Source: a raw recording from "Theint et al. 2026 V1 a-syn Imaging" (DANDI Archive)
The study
Lewy body dementias involve alpha-synuclein aggregates in cortical neurons and impaired visual perception. The authors inject primary visual cortex (V1) of Thy1-jRGECO1a mice with alpha-synuclein pre-formed fibrils, which seed aggregates, or a control solution, and image the awake, head-fixed mice through a cranial window over the following months.

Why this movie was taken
It is one of many recordings of spontaneous or visually evoked activity, and was not chosen for what it shows. It was taken 1 month after injection in upper layers of V1; the file does not say which injection this mouse got. Two-photon imaging of the red calcium indicator jRGECO1a, brighter when neurons and their processes fire; aggregates are not reported. Left: fluorescence. Right: the same field as dF/F against each pixel's 30th percentile, black 0% to white +74%; faint flickering grain is photon noise. By protocol, gratings drifting in one of 8 directions were shown to the opposite eye for 1 s, with 3 s of gray between; onsets and directions are not in the file. Excerpt of 59.6 s, 150 frames, four raw frames (10 Hz) averaged in each, rigidly aligned, smoothed; motion in depth remains, bleaching uncorrected. Pixels 1.1 µm.

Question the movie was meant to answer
Which cells or processes in this field change in fluorescence during grating presentation, when, and how strongly?

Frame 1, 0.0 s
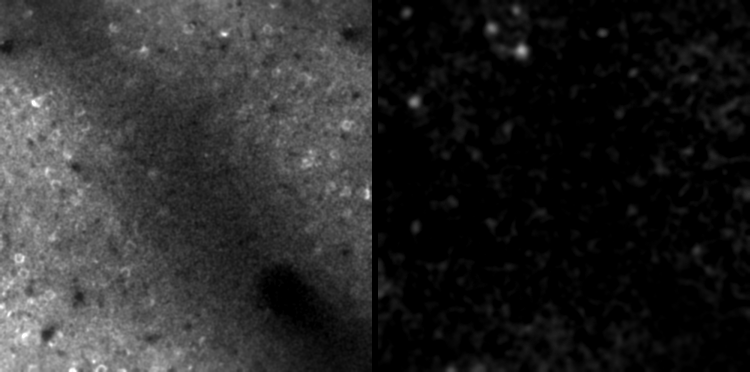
These are excitatory neurons, mostly pyramidal cells, in upper-layer V1 of an awake mouse, expressing jRGECO1a under the Thy1 promoter. Spikes open voltage-gated calcium channels, and calcium binding brightens the indicator; its decay outlasts the spikes by hundreds of milliseconds. Many somata appear as small rings because the indicator fills the cytoplasm and is largely kept out of the nucleus. The diffuse glow between them is neuropil, the pooled dendrites and axons too fine to resolve. Small dark holes are probably vessels in cross-section, and the broad oblique dark band is probably the shadow of a vessel nearer the surface, so activity beneath it will be under-sampled.

In mouse V1, many such neurons prefer particular grating directions, so each one-second stimulus should recruit a different subset. The recording probes which ones respond, in cortex that received either fibrils or control solution; aggregates themselves cannot be seen.

At this moment the network is mostly quiet. A few compact, soma-sized spots in the upper left of the field stand above baseline, while neuropil is only faintly raised near the right and lower edges, and the close-up shows no convincing cellular transient. Without stimulus times, I cannot say whether those few cells are visually driven or spontaneously active.

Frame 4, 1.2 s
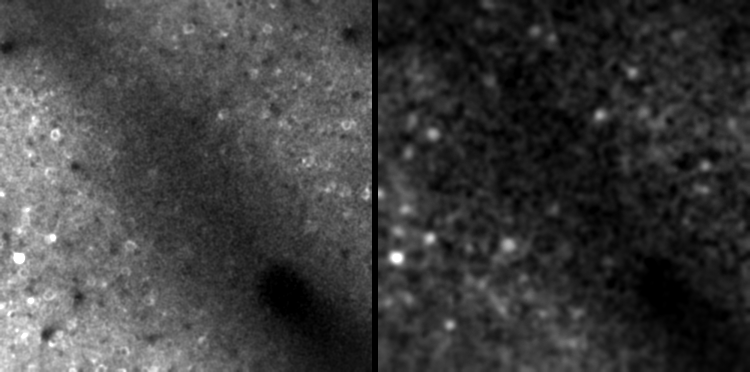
V1 moves from near-quiet into a broader active state, with a few neurons firing hard while the surrounding neuropil brightens. The clearest responder lies near the left edge: its soma is already a visible ring at the start, is only weakly raised at 0.4 s, then reaches the top of the dF/F scale by 0.8 s and stays there, consistent with a spike burst loading the cytoplasm with calcium. A second soma nearer the vessel shadow rises more gently and persists, and a neighbour of the first joins only at 1.2 s, so recruitment is staggered. Neuropil rises in patches on both sides of the shadow, probably reflecting shared synaptic input and local dendritic and axonal activity.

The upper-left spots seen at 0.0 s fade over about 0.8 s as other somata appear, which would suit firing that is ending, though a small shift in depth could contribute. The lumen of the large vessel at the end of the shadow, where no indicator hides stray light from the stimulus display, stays dark throughout. This rise therefore probably precedes any grating, and spontaneous or arousal-linked firing is the likelier cause.

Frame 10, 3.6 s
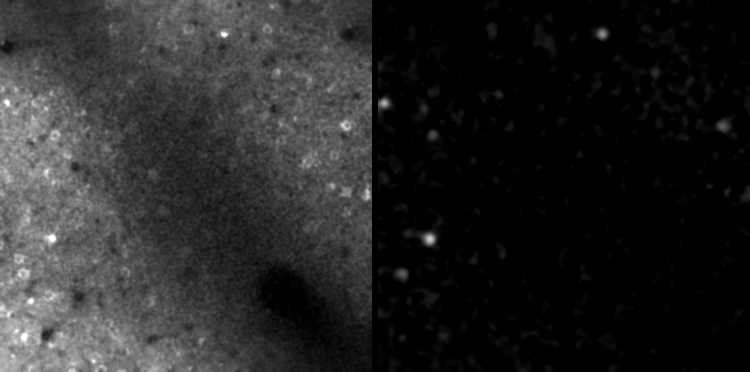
V1 hands activity from one small group of neurons to another, probably as a grating appears. At 1.6 and 2.0 s the lumen of the large vessel, which holds no indicator, brightens in a step, and it is nearly dark again by 2.4 s. Stray light from the display, a known contaminant of such recordings [PMC12119086], is the simplest cause and would put a grating at about 1.6–2.6 s. The strong responder near the left edge fired before that step and is fading. At 2.0 s a soma beside the upper end of the vessel shadow rises by more than 100%, two somata high on the right flank rise by about 40% and 70%, and neuropil brightens most across the upper right, although part of that diffuse rise is stray light.

In Thy1-jRGECO1a mice the signal halves in roughly 0.11–0.18 s after a visual response [PMC6181368]. The soma by the shadow, still high at 2.8 s, must therefore have kept firing. A different soma adjoining the first responder peaks at 2.8–3.2 s, after the inferred offset.

By 3.6 s neuropil sits at or below baseline almost everywhere. Quieter neuropil, a depth shift or vessel dilation could each do this, so I would not read it as network silencing alone.

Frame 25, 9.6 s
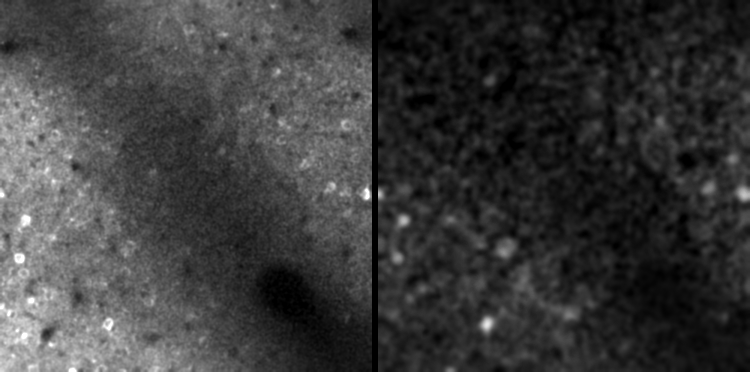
V1 rotates through further small ensembles, and some neurons fire again between gratings. The vessel lumen brightens again at 5.6–6.0 s and at 9.6 s, 4.0 s apart, so gratings probably begin near 1.6, 5.6 and 9.6 s. A soma on the left flank of the shadow is strongly active from 4.0 to 5.6 s, dips around 6.4 s and peaks again at 7.2 s, then fades over more than a second, slowly enough to need continued spikes. At 7.2 s at least two left-edge neurons and one at the right edge fire with it while neuropil stays low, about 0.6 s after a grating should have ended. Two neurons near the left edge brighten together at 4.8, 7.2–7.6 and 9.6 s, perhaps through shared input, though a depth shift could also move neighbours together. At 9.6 s a previously dim soma low on the left flank saturates as the next grating starts, with another bright at the right edge.

Neuropil rises by 4.4–4.8 s, sinks around 6.4–8.4 s, and climbs from 8.8 s, most clearly around the lower-left cells. Both rises begin about a second before the inferred gratings, so spontaneous or arousal-linked activity must contribute to them.

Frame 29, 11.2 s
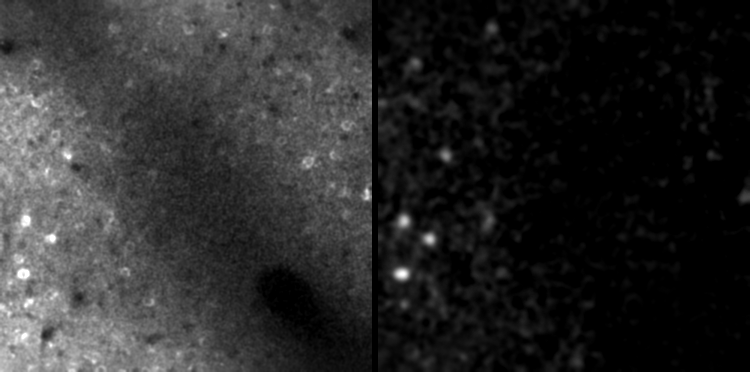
V1 answers the grating that began near 9.6 s and then passes activity to another small ensemble near the left edge. A soma high on the right flank, near baseline at 9.2 s, rises by about 55% at 10.0 s, holds at 10.4 s and fades by 11.2 s. It also rose at 2.0 s and stayed nearly flat between gratings, so it is the best candidate so far for a visually driven neuron. The low left-flank soma that saturated at 9.6 s has lost most of its signal by 10.0 s, as fast indicator decay allows after a short burst.

After the inferred offset near 10.6 s, a soma below the left-edge pair brightens at 10.8 s and saturates at 11.2 s. It peaked at a similar delay at 2.8–3.2 s, so it may be driven by grating offset. The pair separates: the lower member fades by 10.0 s, while the upper one stays bright, sinks by 10.8 s and returns at 11.2 s alongside another neighbour. They therefore do not always fire together. An upper-left soma peaks at 10.8 s and fades within 0.4 s.

Neuropil brightens briefly at lower left at 10.8 s, then drops, most deeply right of the shadow. An uneven depth shift or local change in blood volume could contribute.

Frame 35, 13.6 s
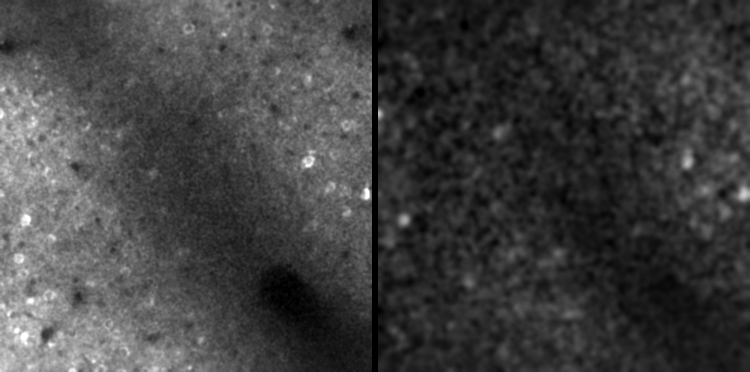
V1 moves from quiet into a broad rise as a grating appears. The four somata lit at 11.2 s lose most of their signal together by 11.6 s; the indicator decays fast enough for this to be the end of a brief burst, though a shared change of focus cannot be excluded. The lower pair member, the same neuron that fired at 0.8 s, is bright at 12.0 s and declines through 13.2 s, slowly enough to need further spikes.

Neuropil, below baseline almost everywhere at 12.4 s, rises slightly right of the shadow from 12.8 s, then jumps across the whole field at 13.6 s. The vessel lumen brightens in that same frame, 4.0 s after its step at 9.6 s, so a grating probably begins near 13.6 s and part of the abrupt jump is stray light. Two right-flank somata flare and the upper pair member returns; each rises well above its surroundings, so stray light cannot explain them. The weaker regional rise comes before the grating and probably reflects spontaneous local synaptic and dendritic activity.

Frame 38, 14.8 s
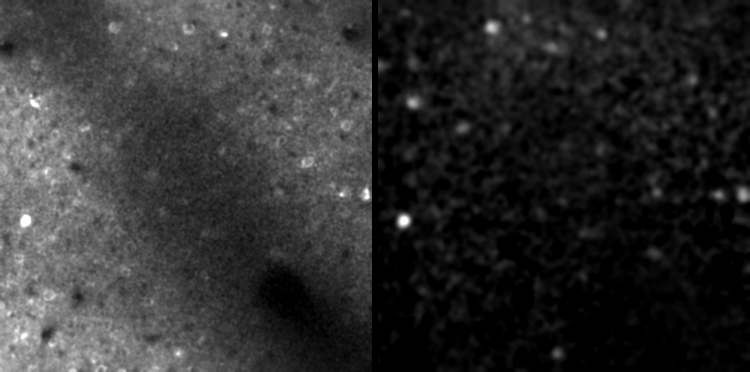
V1's broad response fades as the grating inferred at about 13.6–14.6 s ends, and sparse somatic activity outlasts it. Neuropil stays raised at 14.0 s, strongest right of the shadow and while stray display light still adds to it, fades by 14.4 s and is at or below baseline in parts of the lower field by 14.8 s. One right-flank soma that flared at 13.6 s has lost more than half its signal by 14.0 s, as expected of fast indicator decay after a short burst.

The soma beside the upper end of the shadow, strongly active at 2.0 s, rises again at 14.0 s while neuropil is still high and strengthens through 14.8 s. Rises in two grating windows make it a candidate visual neuron, though it also fired at 4.0–4.8 s.

The upper pair member near the left edge weakens through 14.4 s, then saturates at 14.8 s as its surroundings darken, and the right-edge soma dips and recovers in the same frames, joined by a small neighbour. Both returns follow the inferred offset and are consistent with new bursts; a better-centred focal plane could contribute. Upper-left somata emerge only as neuropil falls, so I would not count them as confident responders.

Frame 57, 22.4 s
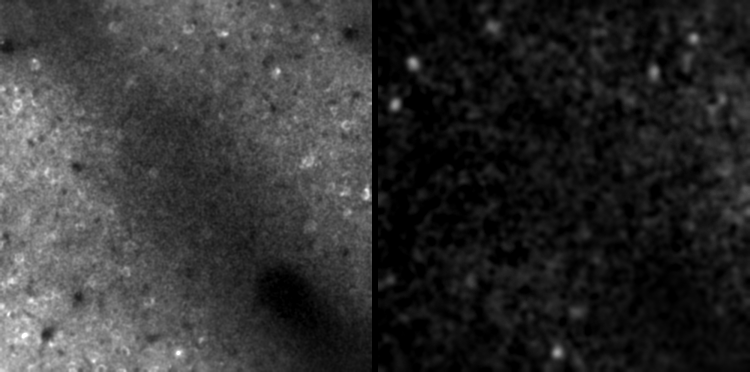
V1 alternates sparse firing with a broad rise that accompanies a grating. The vessel lumen brightens at 17.6–18.0 and 21.6–22.0 s, keeping the 4 s spacing. Neuropil rises modestly at 18.0 s and across the whole field at 22.0 s, nearly as much as at 13.6 s, then falls by 22.4 s; stray display light supplies part of the 22.0 s jump. With that grating the candidate soma high on the right flank rises by about 40% again, a second soma near it does the same, and a lower-left soma saturates at 21.6 s and halves by 22.0 s.

Other firing is less tied to gratings. The second right-flank soma had already saturated at 17.2 s, just before the 17.6 s grating, and stayed lit until 18.4 s. The upper pair member fires at 16.8–17.2 s and more strongly at 18.8–19.2 s, when the right-edge soma joins it. A soma nearer the shadow is lit at 16.0 s, peaks at 19.2 s and is still fading at 20.0 s, so its reappearance does not follow the 4 s cycle.

The soma beside the upper end of the shadow is modestly raised again at 22.0–22.4 s, its third return during or just after a grating, which favours visual drive over a returning focal plane.

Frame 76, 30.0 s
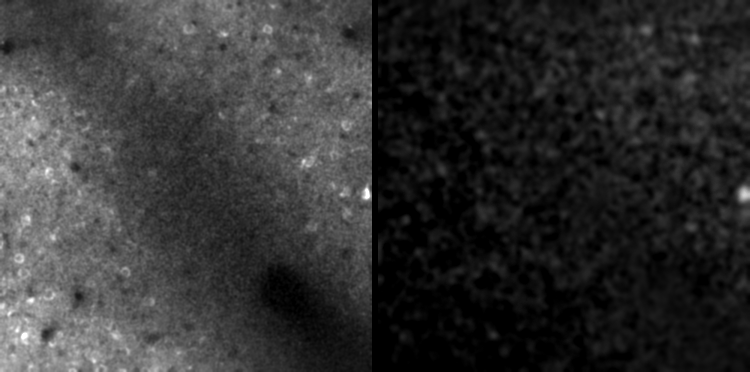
V1 fires a strong scattered ensemble after one grating, falls nearly dark, then rises broadly with another. At 23.2 s, about 0.6 s after the inferred offset, the soma at the upper end of the shadow, several left-edge somata and a right-flank soma are bright together, with neuropil raised mainly left of the shadow. One of the left-edge cells is the soma that peaked after the gratings near 1.6 and 9.6 s, strengthening the case for an offset response.

The right-flank soma stays raised, brightens again with an adjacent neighbour at 24.8 s and is back to baseline by 25.6 s. The vessel lumen brightens at 25.6–26.0 s with only a weak neuropil rise, so not every grating recruits this field strongly; a non-preferred direction or a lower arousal state could explain that.

At 27.6 s a left-flank soma saturates while neuropil drops almost everywhere, and it has halved by 28.0 s. The pattern of other somata changes little, so a burst is likelier than refocusing. The right-edge soma starts to rise at 28.4 s and saturates at 29.6–30.0 s. Neuropil rises across the field at 29.6 s as the lumen brightens, so this grating may strengthen that neuron's firing but did not start it.

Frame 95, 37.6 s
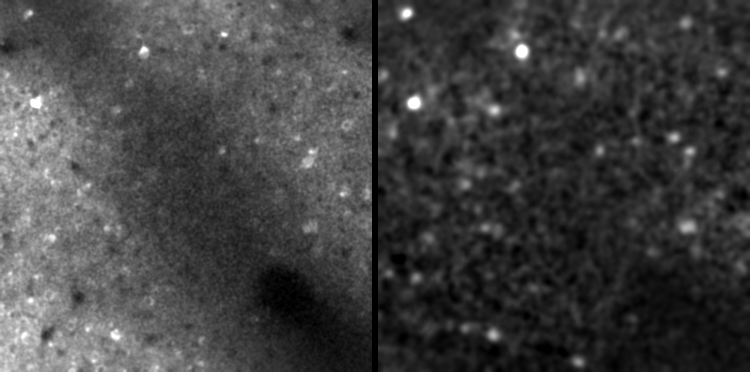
V1 produces two well-supported single-neuron bursts, both ahead of gratings, then a broad rise with strong firing in the upper left. The left-edge neuron that fired at 0.8 s becomes active at 32.8 s, saturates at 33.2–33.6 s and fades by 34.4 s. The right-flank neuron that flared at 13.6 s saturates at 36.4 s with a thin process lit beside it, probably a proximal dendrite, and fades by 37.2 s. Display light reaches the vessel lumen only at 33.6–34.0 and 37.6 s, so neither burst begins with a grating. Within the first of those windows the candidate soma high on the right flank rises by about 50% at 34.0 s, and the soma at the upper end of the shadow by about 80%.

At 31.2–32.0 s the whole field dims, by roughly 10–17% on both flanks and beneath the shadow, then recovers. Rings stay visible, so quieter neuropil or vessel dilation fits as well as a depth shift.

Neuropil and upper-left somata climb from 36.8 s, and three of those somata saturate by 37.6 s as the grating begins. The soma pattern is also changing more than usual here, so a depth shift probably adds to the breadth.

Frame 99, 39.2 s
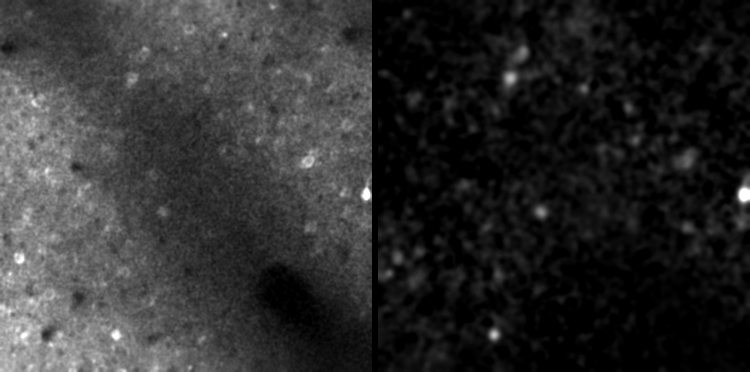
V1's broadest response of the recording so far fills the grating inferred at about 37.6–38.6 s, then collapses within about a second, leaving sparse late activity. Neuropil, already climbing before the grating, peaks at 38.0–38.4 s, most left of the shadow at first, falls by 38.8 s and is at or below baseline in about a third of the field by 39.2 s. Stray light is weaker at 38.4 s than at 38.0 s while neuropil hardly changes, so most of this peak is neural; shared synaptic input, visual or arousal-linked, is the likely cause. The candidate soma high on the right flank rises by nearly 60% at 38.4 s.

Many lower-left somata appear at 38.0 s, and the two brightest are gone by 38.4 s. The indicator decays fast enough for that, but many rings across the field turn over at once, so a depth shift probably contributes.

A left-edge soma already visible as a ring brightens at 38.8 s and weakens by 39.2 s. The right-edge soma, dim but visible beforehand, saturates at 39.2 s. Both peaks fall after the inferred offset; the right-edge neuron also fired after earlier gratings, so it may respond to offset or fire spontaneously.

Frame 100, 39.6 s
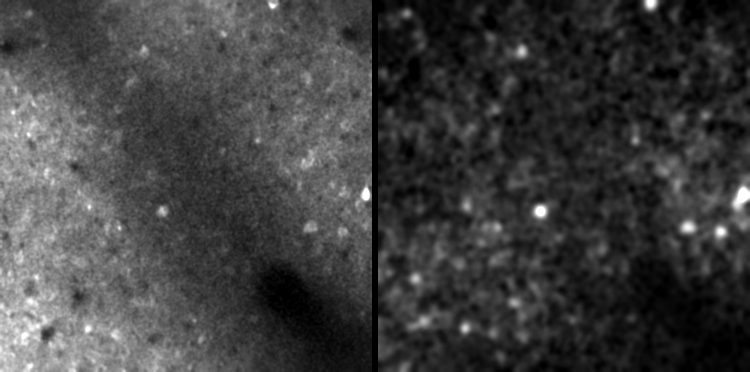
V1 rebounds into a patchy rise outside any grating, with one neuron beneath the vessel shadow as the best candidate for new firing. That soma is already visible and raised by about two thirds at 39.2 s, then more than doubles its signal by 39.6 s without obvious displacement, far above the rise around it, consistent with further calcium entry. Two right-flank somata, faint beforehand, also brighten, while the right-edge soma stays saturated.

Neuropil recovers mainly at lower left and near those right-flank cells, almost as strongly as in the 13.6 s rise. The vessel lumen is nearly dark, and the next grating is not due until about 41.6 s, so this activity is spontaneous or arousal-linked, not stray light or a fresh visual response.

Over the same 0.4 s, distinct rings on both flanks fade or vanish while a top-edge soma appears, and the soma pattern departs from its neighbours as much as anywhere in the recording so far. A depth shift therefore probably contributes to the recovery. A left-edge ring, conspicuous at 39.2 s, is lost too; fast indicator decay or loss of focus could each explain it.

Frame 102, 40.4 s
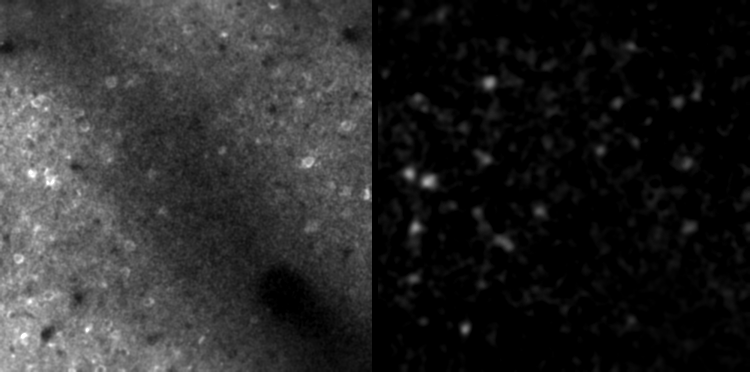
V1 drops from this rise into another near-dark state, and the neurons lit at 39.6 s fade together. The soma beneath the vessel shadow falls by about half in each 0.4 s step, from saturation to a dim spot at 40.4 s, without visibly moving. jRGECO1a decays faster than that in Thy1 mice, so the neuron probably kept firing at a falling rate. Measured against its immediate surroundings its rise was also far larger than theirs, so firing remains the best reading of the burst at 39.6 s. The right-edge soma is still bright at 40.0 s but near baseline 0.4 s later, and the two right-flank somata also dim, one more completely.

Neuropil falls at 40.0 s, then sinks to or below baseline over most of the field by 40.4 s, as many sharp rings stand out on both flanks. Loss of the diffuse signal would itself make rings easier to see, so quieter neuropil and a depth shift both remain possible.

Two neighbouring left-edge somata, modestly raised at 40.0 s, stay raised as their surroundings darken. Firing or better focus could explain them; either way they precede the grating expected near 41.6 s.

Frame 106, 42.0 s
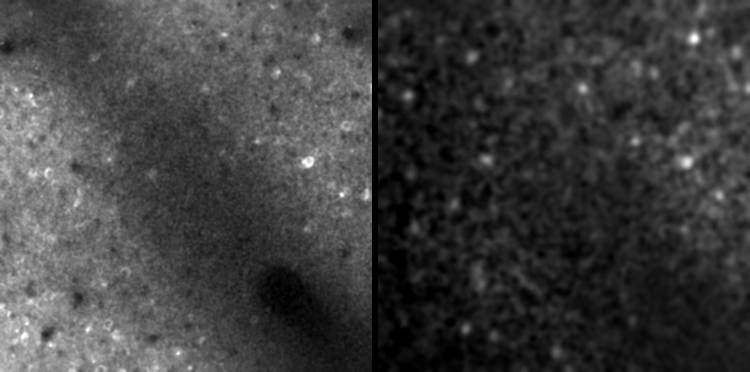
One right-flank V1 neuron fires strongly as a grating begins, and a broad neuropil rise follows. Its soma, the one that burst at 36.4 s, is already a ring at 40.4 s and stays near baseline through 41.2 s. By 41.6 s it saturates, with a thin process lit on one side. Calcium entry is the best explanation, and the process is probably a proximal dendrite loaded by back-propagating spikes. By 42.0 s the soma is dimmer but still bright. A neighbour lit beside it at 41.6 s has lost most of its signal 0.4 s later, which fast indicator decay allows after a brief burst.

The left-edge pair has almost vanished by 40.8 s, so whether it fired or came briefly into focus stays unresolved.

Neuropil lifts weakly at 41.2 s, sinks, then rises across the field by 42.0 s, most on the upper right. The vessel lumen starts to brighten at 41.6 s and is brightest at 42.0 s, so part of that jump is stray light. The soma that saturates high on the right flank at 42.0 s stands 70% above its surroundings and is the candidate that rose with earlier gratings, so visual drive is likely there. The burst of the first neuron fits the same grating, but its burst at 36.4 s fell outside one.

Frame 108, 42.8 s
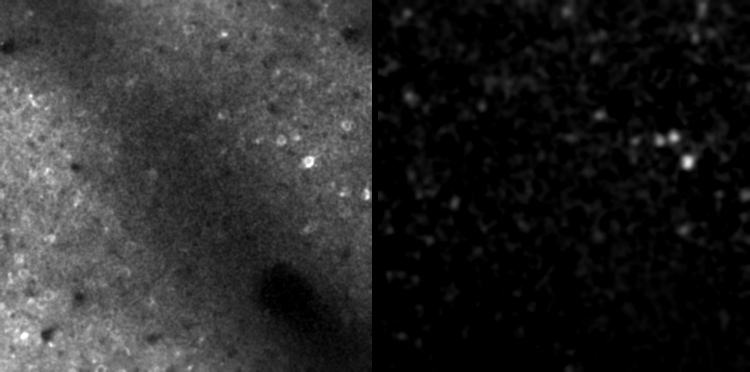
The right-flank neuron holds its calcium while V1's broad response collapses around it. Its soma brightens again to saturation at 42.4 s, then stays bright at 42.8 s, only slightly dimmer, after neuropil has fallen to or below baseline over most of the field. Because jRGECO1a decays within a few hundred milliseconds, a signal that outlasts its surroundings by this much means further spikes after the first burst, with a lull near 42.0 s. The firing carries on past the end of the grating, inferred near 42.6 s.

Two somata just beside it, only a faint trace at 42.4 s, become distinct rings at 42.8 s as the neuropil darkens. A depth shift or better contrast could reveal them, so I would not call them co-active. The upper-right soma saturated at 42.0 s falls to about half by 42.4 s and a third by 42.8 s. That is an ordinary end to a visual response and needs no change of focus.

Stray display light is mostly gone by 42.4 s, which explains part of the fall in the diffuse signal. The deeper loss by 42.8 s resembles the earlier dips; quieter neuropil, vessel dilation and a depth shift all remain possible.

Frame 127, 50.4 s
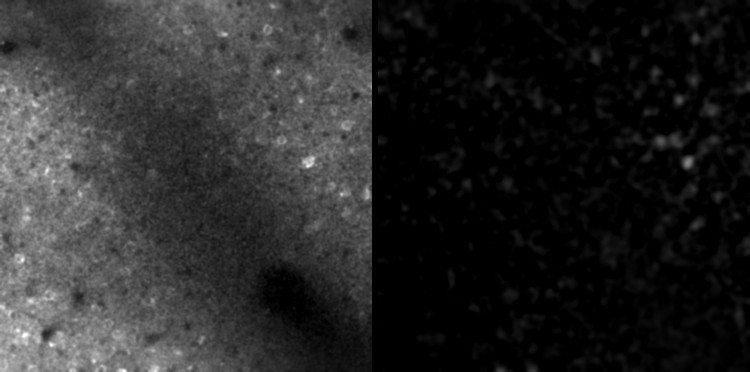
One right-flank V1 neuron keeps firing in irregular bursts while the rest of the field dims and recovers. At 43.2 s it is still saturated, almost alone, as the whole field darkens by roughly 8–18% until 44.0 s. It falls near baseline at 43.6–44.0 s, climbs from 44.4 s to saturation at 45.2–45.6 s, dims by 46.0 s, saturates again at 46.8–47.2 s and is moderately raised from 48.4 to 50.4 s. The vessel lumen brightens at 45.6–46.0 and 49.6–50.0 s, so these bursts are not tied to gratings. A signal this local during the dimming supports real firing.

A left-edge soma, already a ring at 44.0 s, peaks at 45.2 s, just ahead of the grating. A left-flank soma near the shadow fits the grating better: it jumps by about 100% at 45.6 s and fades by 46.4 s, then lights more weakly at 47.6–48.0 s. Neuropil rises broadly by 45.6 s but only modestly at 49.6 s, when no single neuron responds strongly.

Another left-flank soma builds from 45.2 s, peaks around 48.0–48.4 s and is gone by 49.6 s, between gratings and probably spontaneous. The left flank then loses its signal by 50.0 s, leaving weak right-flank activity at 50.4 s.

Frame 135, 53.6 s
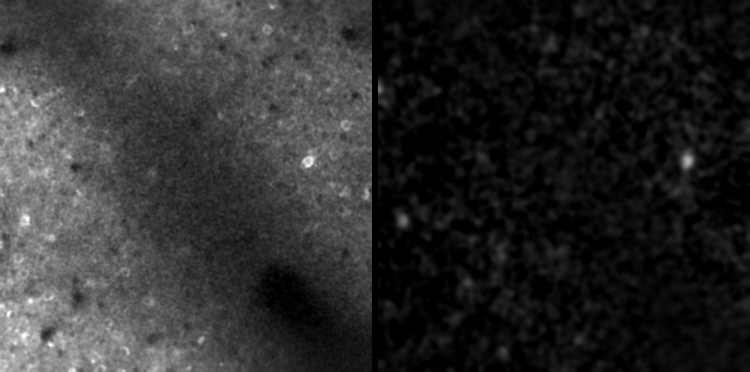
V1 passes through another near-dark state and recovers only a weak, diffuse activity level, from which one right-flank neuron again stands out. Signal is low over much of the field at 50.8 s, most on the left flank, and lost almost everywhere by 51.6 s. The rings that remain keep their usual pattern through 51.2–52.0 s, so quieter neuropil or a change in blood volume is at least as likely as a shift in depth; the recording cannot tell them apart.

Neuropil returns from the lower field at 52.0 s and is faintly raised on both flanks by 52.4 s, more than a second before display light reaches the vessel lumen at 53.6 s. This recovery is therefore not driven by a grating.

The right-flank soma, which burst repeatedly earlier, stays in view as a ring, rises moderately at 52.0–52.4 s, weakens by 52.8 s, then brightens at 53.6 s while nearby neuropil remains low. That favours renewed calcium entry. The later rise coincides with the inferred grating onset, but the earlier one does not, so visual drive is uncertain. A left-edge soma also lights at 53.6 s; its abrupt appearance leaves firing and refocusing unresolved.

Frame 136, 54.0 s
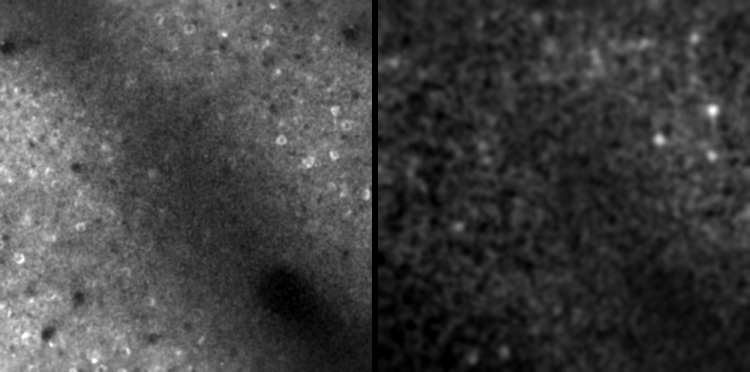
V1's activity passes from one right-flank neuron to several of its neighbours within 0.4 s, during a grating inferred at about 53.6–54.6 s. The neuron bright at 53.6 s loses more than half its signal while its ring stays in view. jRGECO1a decays fast enough for this to be the end of a short burst, so renewed calcium entry remains the best reading of 53.6 s.

Three neighbours with no clear rings at 53.6 s are sharply outlined at 54.0 s. The brightest rises by nearly 70% above its surroundings with a faint process trailing from it, perhaps a proximal dendrite, and the candidate soma higher on the right flank rises by nearly 40% as it did with earlier gratings. Firing evoked by the grating is the simplest account, though a small depth shift could sharpen some of these rings. The left-edge soma vanishes as a different ring sharpens below it, which may reflect either.

Neuropil rises over nearly the whole field, more in the upper half. The vessel lumen also reaches one of its brighter levels, so stray light supplies part of this abrupt rise; shared synaptic input probably supplies the rest.

